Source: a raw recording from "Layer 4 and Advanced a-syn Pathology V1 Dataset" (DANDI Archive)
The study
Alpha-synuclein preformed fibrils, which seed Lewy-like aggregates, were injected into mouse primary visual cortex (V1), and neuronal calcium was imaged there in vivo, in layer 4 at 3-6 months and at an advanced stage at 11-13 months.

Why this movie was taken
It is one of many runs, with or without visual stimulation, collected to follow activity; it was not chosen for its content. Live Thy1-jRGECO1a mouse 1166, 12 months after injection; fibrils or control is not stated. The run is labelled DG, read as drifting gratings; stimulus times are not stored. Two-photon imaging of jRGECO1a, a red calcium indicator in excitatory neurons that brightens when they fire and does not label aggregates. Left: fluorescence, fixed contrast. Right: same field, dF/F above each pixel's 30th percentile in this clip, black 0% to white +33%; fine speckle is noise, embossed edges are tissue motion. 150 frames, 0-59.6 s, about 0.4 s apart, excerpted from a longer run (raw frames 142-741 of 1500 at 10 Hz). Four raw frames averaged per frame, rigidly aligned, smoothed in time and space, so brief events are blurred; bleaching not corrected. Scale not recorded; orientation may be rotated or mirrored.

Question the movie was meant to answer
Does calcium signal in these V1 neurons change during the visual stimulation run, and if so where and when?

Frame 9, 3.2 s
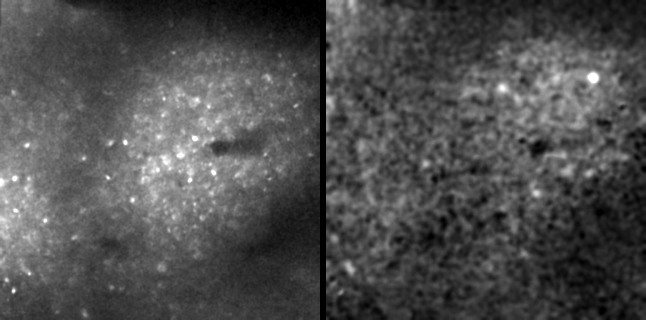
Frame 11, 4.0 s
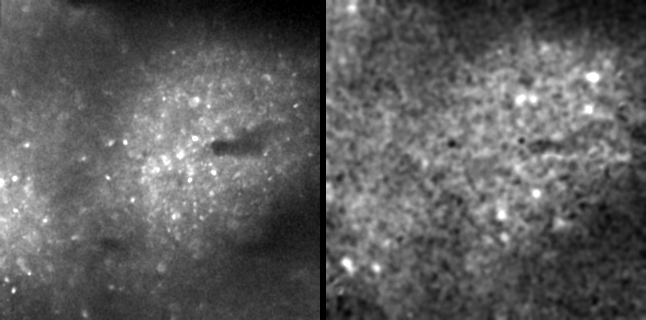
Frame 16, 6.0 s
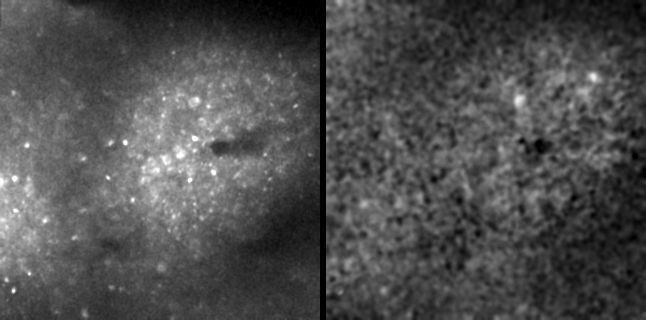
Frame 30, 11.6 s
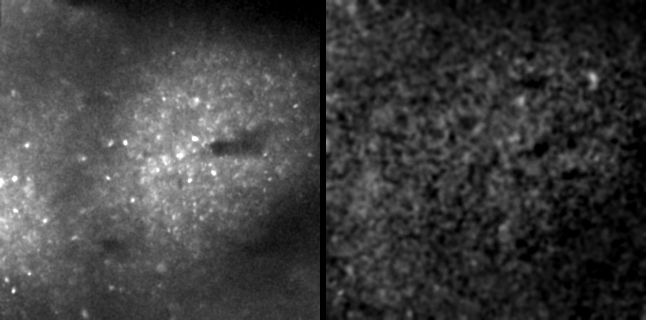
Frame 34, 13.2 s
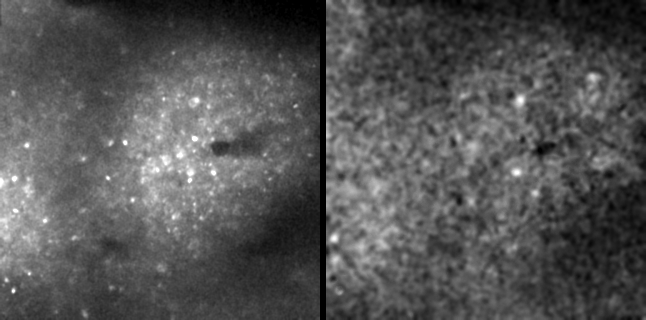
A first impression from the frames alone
Two neuron groups fire at nearly opposite phases of one 4 s cycle. The early group fires at about 13.2, 20.0, 40.0, 45.2, 49.2 and 57.2 s. The late group fires about 1.8 s later in the cycle, near 2.6, 6.8, 10.6, 18.6, 22.8, 30.6 and 42.4 s. Local sites share the 4.0 s period (66 sites, per the notes), and movement does not. A handover close to half a cycle suggests stimulus-onset and stimulus-offset groups, or grating- and blank-preferring groups. Drifting gratings are normally read as recruiting direction-tuned cells at onset, so a reliable late group that may be driven by withdrawal or blank deserves attention, especially in cortex that may carry alpha-synuclein.

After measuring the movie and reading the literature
Two neuron groups alternate within each stimulus cycle
In a mouse being shown repeated visual stimuli, 15 of 56 measured spots in visual cortex followed a 4-second cycle, seven brightening early and eight about 1.5 seconds later, and both groups recurred in two other mice, but without stimulus times nobody can say from this which group answers the stimulus appearing and which its disappearing.

Say first what could not be tested: stimulus times are not stored, so which event drives which group is unknown, and treatment is not stated, so nothing here bears on alpha-synuclein.

What is seen is two groups of neuron-like sites, active at different moments of a 4 s cycle. Of 56 sites chosen by variance alone, 15 lock to 4.0 s: seven early, eight late, about 1.5 s apart, somewhat less than half a cycle. Six neighbouring periods give none or one. Lags repeat between odd and even cycles, and two components fit better than one. The early sites stay up for about 2.4 s; the late ones give a 1.2 s event, and the cell at (230,77) peaks at 2.4-2.8 s in 13 of 14 cycles. The groups are intermingled. The other 41 sites do not lock, and one of the reader's two late cells appears irregular.

Processing is an unlikely source. Rigid alignment, four-frame averaging and 1-2-1 smoothing blur events over about a second and could merge or widen responses, but cannot split interspersed sites into two phases. The excerpt covers only 15 cycles. The percentile baseline affects the right panel, which I did not use. Neuropil subtraction is not the cause, since raw traces show both phases. Shift has no peak at this period; sharpness has a slight one, and removing both keeps the groups.

In other mice, both groups recur in two of three further stimulation runs; the third, from the same mouse, has 18 of 18 locked sites in the late phase. Two spontaneous runs have 0 of 82, though injected signals show that weak locking there would be missed. Once each clip's start is added, the phases line up across mice better than random starts would (p=0.029). That the cycle is the stimulus is an inference from these facts.

If each cycle is blank then drift, the early group is the ordinary grating response and the late one an offset transient, as the reader proposed. If something appears near 0 s and drifts from 2 s, the late group is an onset transient. The plateau favours the first, the all-late field the second, and I leave them equal.

The nearest paper I opened shows onset- and offset-dominated neurons in alert mouse V1; another refers to the OFF response as well known. What is left as new is only its occurrence in this dataset. The deciding test is the stimulus log aligned to full-rate traces. The result is real and repeats, and is most likely ordinary visual physiology.

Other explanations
1. Neuropil over-subtraction: unlikely here (about 3%); unsubtracted traces show both phases and the ring phase (about 1.5 s) lies between them. It may well explain negatively skewed anti-phase pixel peaks in rec_16238530. 
2. Motion or focus: about 3%; no shift peak, groups survive regression, static punctum flat. Against me: sharpness ratio 1.48, and axial motion cannot be excluded from one plane. 
3. One population with a continuum of latencies: about 7%; against it the empty gap (0 of 24 sites at the looser threshold) and two-component fit; for it, one intermediate site in each of two other movies. 
4. Screen light leak: cannot give two cell-specific phases, may add to the field-wide 0.25 Hz swing; about 1%. 
5. Spontaneous rhythm: about 1%; none in spontaneous runs, though sensitivity there was limited. 
6. Alpha-synuclein effect: untestable, treatment not stated.

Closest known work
Nearest: PMC9072422 (passages opened): two-photon imaging in alert mouse V1, neurons dominated by luminance onset or offset; same idea, but it maps receptive fields, uses GCaMP6s in young healthy mice, and finds spatial clustering that my 15 sites do not show. Left as new: only the occurrence of two phase groups in grating-labelled runs of jRGECO1a mice at 12 months in this dataset. 
PMC4537103 (passages opened): a grating flash gives early and late responses in V1 neurons, and calls the OFF response well known; differs, since here different sites take the two phases. 
PMC6098074 (passages opened): gratings 2 s, grey 3 s, response averaged only during the stimulus, so offset cells would not be reported. 
PMC11039481 (passages opened): V1 grating and delayed illusory-grating responses; no offset group in passages read. 
PMC8643497 (passages opened): fibril-seeded mice, somatosensory cortex, hyperreactivity; no visual phases in passages read. 
PMC13175198 (abstract only): visual evoked potentials in fibril mice.

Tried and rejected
Pixel-peak phase map: not specific against null frequencies. Recovering the order of directions from cycle similarity: isolated late-group hits at lags 3, 8 and 11, none early, not corrected for multiple lags, so no claim. Spatial segregation: none. Assigning onset and offset: not decidable.

